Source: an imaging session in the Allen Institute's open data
# Twin inputs on separate branches of a visual cortex neuron

Two spots on dendrites in a mouse's visual cortex lie 78 µm apart, on different branches. When one received a large pulse of glutamate, the other received a pulse at the same moment nine times out of ten. They did this during films and in front of a grey screen, while the mouse ran and while it sat. Spots just 2 µm from the first shared almost nothing with the second. The simplest explanation is that one axon supplies both. One of these branches could not be tied to the neuron under study, but a second pair, 25 µm apart, sits on two branches that both follow its firing.

The most striking pair was barely linked to that neuron's output. It answers best to a direction of motion that never produced a burst. That mismatch runs through the session: the cell receives detailed information about every direction and responds to a narrow part of it.

## The cell and the experiment

A pyramidal neuron in layer 2/3 of primary visual cortex carries thousands of excitatory synapses. Its basal dendrites, which spread around the cell body, collect input largely from layer 4 and from neighbouring cells. Its apical dendrites climb towards the surface, where they also meet axons from distant areas.

Here one such neuron, in a four-month-old male mouse, made two fluorescent sensors. A green one, iGluSnFR4f, reported glutamate arriving at its membrane. Other work shows that this sensor can resolve release at single synapses in the living brain (Nature Methods, 2025, PMC12904790). A red calcium sensor, RCaMP3, reported the cell's own activity.

The microscope sampled two depths at once, each about 120 to 140 times a second. At 138 µm it saw the cell body and 99 input sites on five stretches of dendrite. At 72 µm it saw 31 more. I call these basal and apical from their position, and the cell pyramidal from its spiny dendrites. A site is a spot of glutamate signal, probably dominated by one synapse, and spots within about a micrometre count as one. Its signal includes a floor of noise, so percentage changes understate the true changes in release.

For 65 minutes the head-fixed mouse watched drifting gratings, natural film clips, shuffled versions of the clips, and "zebra noise", a film of shifting black and white stripes. Each film played five times and each of eight grating directions twenty times. A grey screen filled short gaps and blank trials, under three usable minutes in all. The mouse had no task and ran about half the time. Glutamate began to rise 80 to 90 ms after a grating appeared, at both depths.

The cell body gave 269 large calcium transients in its 49 usable minutes, or 5.5 a minute, with a median rise of 36%. I call them bursts, because they probably reflect several spikes each. Single spikes may have gone unseen.

## A few distant sites are twins

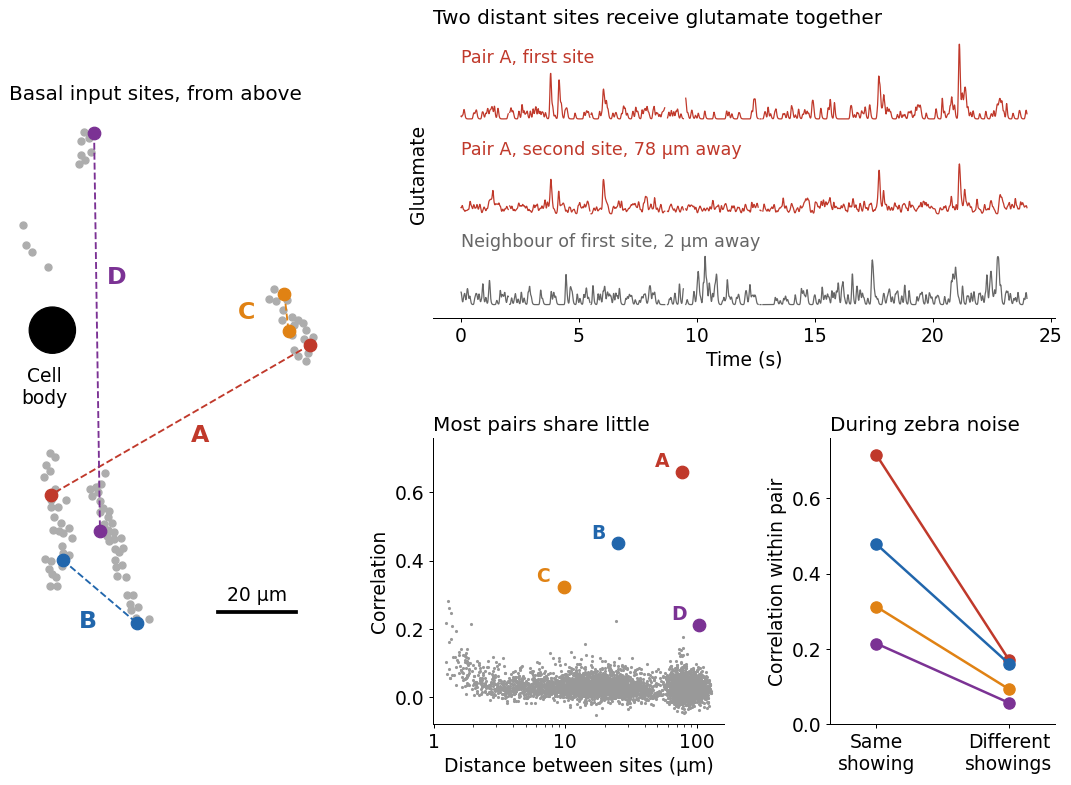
Most of the inputs act almost independently. Among 8,211 pairs of sites at least 3 µm apart, the median correlation was 0.02, and 99% of pairs fell below 0.09. Four basal pairs stood out. Pair A correlated at 0.66 across 78 µm, pair B at 0.45 across 25 µm, pair C at 0.32 across 10 µm, and pair D at 0.21 across 103 µm. A fifth high value probably reflects signal spreading from a member of pair B to its neighbour. Only pair C lay within one imaged stretch, which seems to hold two branches side by side.

Large glutamate events, four standard deviations above a site's mean, were sparse: a typical site had about six a minute. In pair A, 91% of them coincided with a clear event at the partner, against 5% by chance. In pairs B and C about 60% did, against roughly 11%. Neither partner led the other by as much as 10 ms.

Brain movement explains this poorly. Movement did leave a small, fast ripple across many sites, but pair A correlated at 0.63 in the still mouse and 0.69 in the running mouse. The three nearest neighbours of its first site correlated with the distant partner at 0.03 or less. Those of its second site reached at most 0.17, at distances short enough for signal to spread. Nor did the pair need a shared picture, since it correlated at 0.67 on a grey screen.

Paired recordings and anatomy have long shown that one cortical axon often makes several synapses on its target. Pairs A, B and C behave as synapses of a shared axon should. Once noise is allowed for, the partners' responses to zebra noise were nearly identical, with similarities of 0.83 to 1.0. Pair D, at 0.65, is doubtful. No axon was traced, so two tightly synchronised source cells remain possible. Still, at least six of the 99 basal sites appear to have a twin within this small sample.

Pair B is the best case for a double contact on this neuron, because calcium rose in both its branches when the cell body burst. The stretch carrying pair C and the first site of pair A showed no detectable rise. Its calcium signal may simply be too faint, or it may belong to another labelled cell.

The twins also show where variability comes from. Within one showing of zebra noise, pair A correlated at 0.71. Between different showings of the same film it correlated at 0.17. In all four pairs, two thirds to three quarters of the shared signal did not repeat with the film. Chance failures of release at separate synapses cannot produce shared fluctuations. Much of the unreliability of these inputs must therefore arise upstream, probably in the firing of the source cell. Eye movements, which I could not measure, may contribute.

## Neighbours are nearly strangers

Closeness on a branch bought little. Basal sites less than 2 µm apart correlated at 0.10, but at that range light and glutamate can spread from one to the other. Sites 3 to 10 µm apart correlated at 0.033, and sites on different stretches at 0.026. This small excess beat shuffled positions, but it lay in fluctuations unrelated to the stimulus.

Beyond 3 µm, the visual responses themselves were no more alike among neighbours. Their similarity during zebra noise was 0.09 at 3 to 10 µm, 0.07 across branches and 0.08 across the two depths. The advantage for neighbours was within chance (p = 0.18). Other studies have found local clusters of related inputs in visual cortex. On these stretches any such clustering is weak, or confined to distances too short to resolve.

## The inputs cover every direction, and the cell picks one

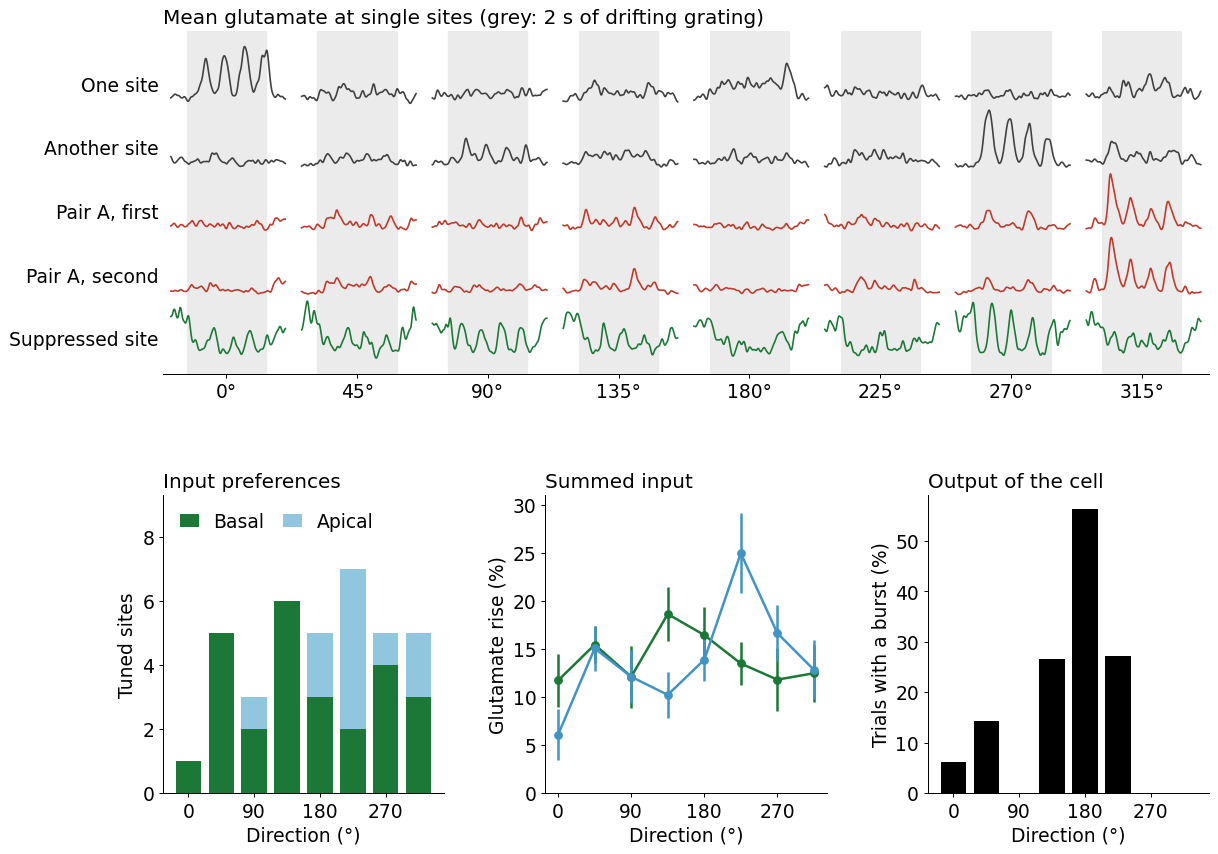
The cell body was selective. It burst on 9 of 16 usable trials with the grating direction labelled 180°, and on 1 of 16 with the opposite direction. It burst on about a quarter of trials at the two flanking directions, and on none of 41 trials at 90°, 270° and 315°. The mouse ran on a similar share of trials for every direction.

The inputs were far more varied. Direction significantly affected 39 of the 130 sites. Of the 37 that gratings excited, only five preferred 180°, and every direction had at least one supporter. Together the sites identified the direction on 80% of held-out trials, where guessing gives 12.5%. Pair A preferred 315° at both of its sites.

Added up, the basal input was almost flat. It rose 12 to 19% above the preceding grey interval, with no reliable difference between directions (p = 0.55). Even blank trials gave 8%, so part of this rise is probably recovery from a dip between gratings. The apical input did lean one way, rising 25% at 225° and 6% at 0° (p = 0.001). That preference held in both halves of the trials, but it lies one step from the cell's own and rests mostly on one branch. The difference between the basal and apical curves was itself not significant.

Timing offered another route to selectivity. At 95 sites glutamate pulsed in step with the passing bars, twice a second, as expected from source cells that care where light and dark fall. Had those pulses lined up only at 180°, they could have driven the cell without any change in the mean. They did not: the summed pulsing was no larger at 180° than at several directions the cell ignored.

Mixed input tuning on a selective cell is a familiar result. The usual explanation is that the spike threshold magnifies a small bias, helped by inhibition and unequal synaptic strengths. This session fits that account without proving it, because the sensor reports the glutamate that arrives and not the current it causes.

## Some excitatory inputs are turned down by patterns

Five sites, two basal and three apical, received 25 to 43% less glutamate during gratings than during blank trials. The strongest case, on the stretch of uncertain ownership, was suppressed by all eight directions, in both the running and the still mouse. Its signal also fell by 29 to 41% during the three kinds of film.

Both members of pair B behaved this way, falling by about 30%, although only one passed the statistical test alone. Seeing the same suppression on two branches argues against a local optical artefact.

Neurons that fire steadily to a uniform field and are quieted by contrast are known in the mouse retina, thalamus and cortex. Such cells may supply these synapses, though their location is unknown. For this neuron, a pattern on the screen takes away some excitation while adding other excitation.

## Bursts ride on a brief rise in input

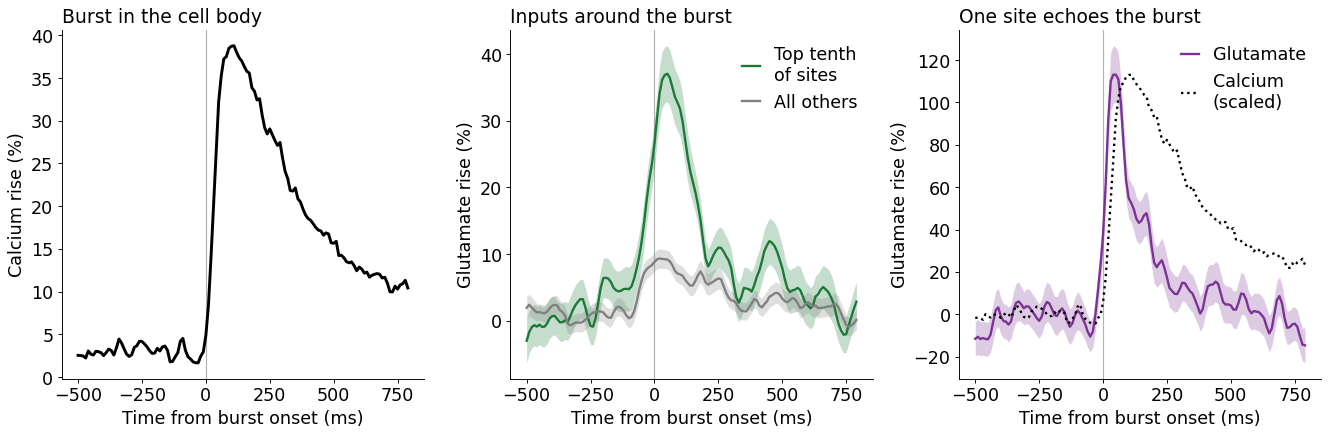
Around 184 well-isolated bursts, the input gave little warning. Basal glutamate was within 2% of its usual level until the last 100 ms. It was 6% higher in that final interval and 13% higher during the first 100 ms of the burst. Apical glutamate rose less, by about 5%.

The rise was widespread but uneven. It was significant at roughly a third of the sites. The most involved tenth, chosen on one half of the bursts and measured on the other, rose by 34%, against 9% for the rest. That tenth supplied about a third of the total increase.

A weighted combination of sites told a burst from a nearby quiet moment 80% of the time, where chance is 50% and the plain sum reached 71%. Using only the 100 ms before onset, it managed 63%. Much of the association is thus simultaneous, and cannot show that these inputs started the burst.

The picture on the screen was only part of the trigger. During zebra noise, basal glutamate rose 10% around bursts. It rose about 4% at the same frames on showings when the cell stayed quiet. The cell probably bursts when a suitable image meets a surge in a group of cells with which it tends to be active. That surge could come from chance, arousal or a shift of gaze.

That group partly shares the cell's taste. The 13 sites most tied to bursts outside the grating trials were, as a group, clearly tuned for direction. They rose 53% at 135°, 37% at 180° and 26% at 0°. Their peak misses the cell's by one step, and they answered 45° about as well as 180°. Pair C belonged to this group. The two sites of pair A ranked only 77th and 124th of 130, so twins are not necessarily linked to the cell's output.

One basal site, about 40 µm from the cell body, looked more like an echo than a cause. It gave no advance signal, then more than doubled, peaking 50 ms after burst onset during the steep rise in calcium. Larger bursts brought larger pulses (rank correlation 0.39). On the same film frames without a burst, its response was a fifth as large. Red light leaking into the green signal cannot explain this, because the pulse had halved by the time calcium peaked.

My guess is that this site reports the cell's own axon, either making a synapse on its parent or passing close to the dendrite. Slice recordings find such self-synapses mainly in layer 5 pyramidal cells and rarely in layer 2/3 (Nature Communications, 2018, PMC6244208). A closely coupled neighbouring neuron would look much the same. Leaving this site out lowered the 80% score to 75%.

## Stripes and running change output more than mean input

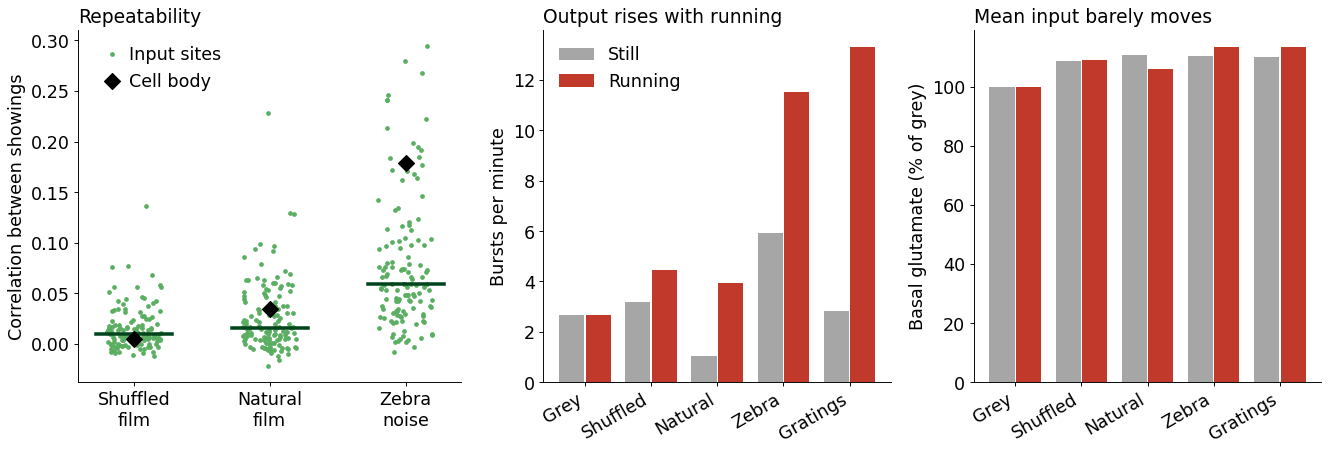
Zebra noise gripped the inputs far better than natural scenes did. Over equal three-minute samples, 116 of 130 sites responded repeatably to zebra noise, 54 to natural film and 31 to shuffled film. The median correlation between showings was 0.059, 0.016 and 0.010. The advantage of zebra noise held in both the still and the running mouse.

The cell body also favoured zebra noise. Its correlation between showings was 0.18, about the same as that of the summed basal input, against 0.03 for natural film. It burst 8.4 times a minute during zebra noise, 3.9 during shuffled film, 2.5 during natural film and 2.7 on a grey screen. Even so, a zebra burst recurred at the same moment of another showing only 15% of the time, against 5% by chance.

Mean glutamate differed much less, standing 12% above grey for zebra noise and 7% for natural film. Sharp, high-contrast edges probably gather release into repeatable peaks, and peaks are what cross a threshold. The films also differed in size and content, so this does not show a general indifference to natural scenes.

Running doubled the burst rate, from 3.8 to 7.6 a minute. With stimulus and time in the session matched, the increase was 1.7-fold, and within single showings it was 1.5-fold (p = 0.01). It was largest during gratings and absent on grey, though grey yielded only seven bursts. Yet mean basal glutamate rose only 1%, and apical glutamate fell about 5%, on a sliding baseline that would mute slow changes. The part of the basal signal locked to zebra noise did not grow reliably either.

Basal glutamate did rise briefly, by 10%, around 32 starts of running. The wheel was already creeping by then and the apical sites showed no rise, so this is weak evidence for a signal that precedes movement.

Running is known to strengthen visual responses in this area. Neuromodulators and changes in inhibition are both implicated, and a simple release from inhibition is disputed (eLife, 2016, PMC5030095). Here the extra output came without a sustained increase of comparable size in the sampled excitation. A change in the cell's excitability could explain that. So could slightly sharper input peaks, or synapses out of view.

Output also drifted. Bursts fell from 20 a minute in the first zebra showing to 3 in the last, with similar amounts of running, while the film-locked basal input kept its strength. The cell body dimmed by a quarter in both colours over that time. Fading of the sensors, a drift of focus or an effect of the light is therefore as plausible as adaptation.

## What one cell can show

These are 130 sites out of thousands, around one neuron in one mouse. Inhibition was invisible, and active synapses were easier to find than quiet ones. Calcium rose with bursts in every imaged stretch but one, as expected if they belong to this cell. The exception holds 21 sites, and the basal input was no better tuned for direction without them.

Within those limits, the session shows dendrites on which synapses a few micrometres apart carry different messages and a few distant ones carry the same message. The cell fires sparingly from this mixture. Its bursts go with brief, uneven surges of input, while the average supply of glutamate changes little between busy and quiet periods.

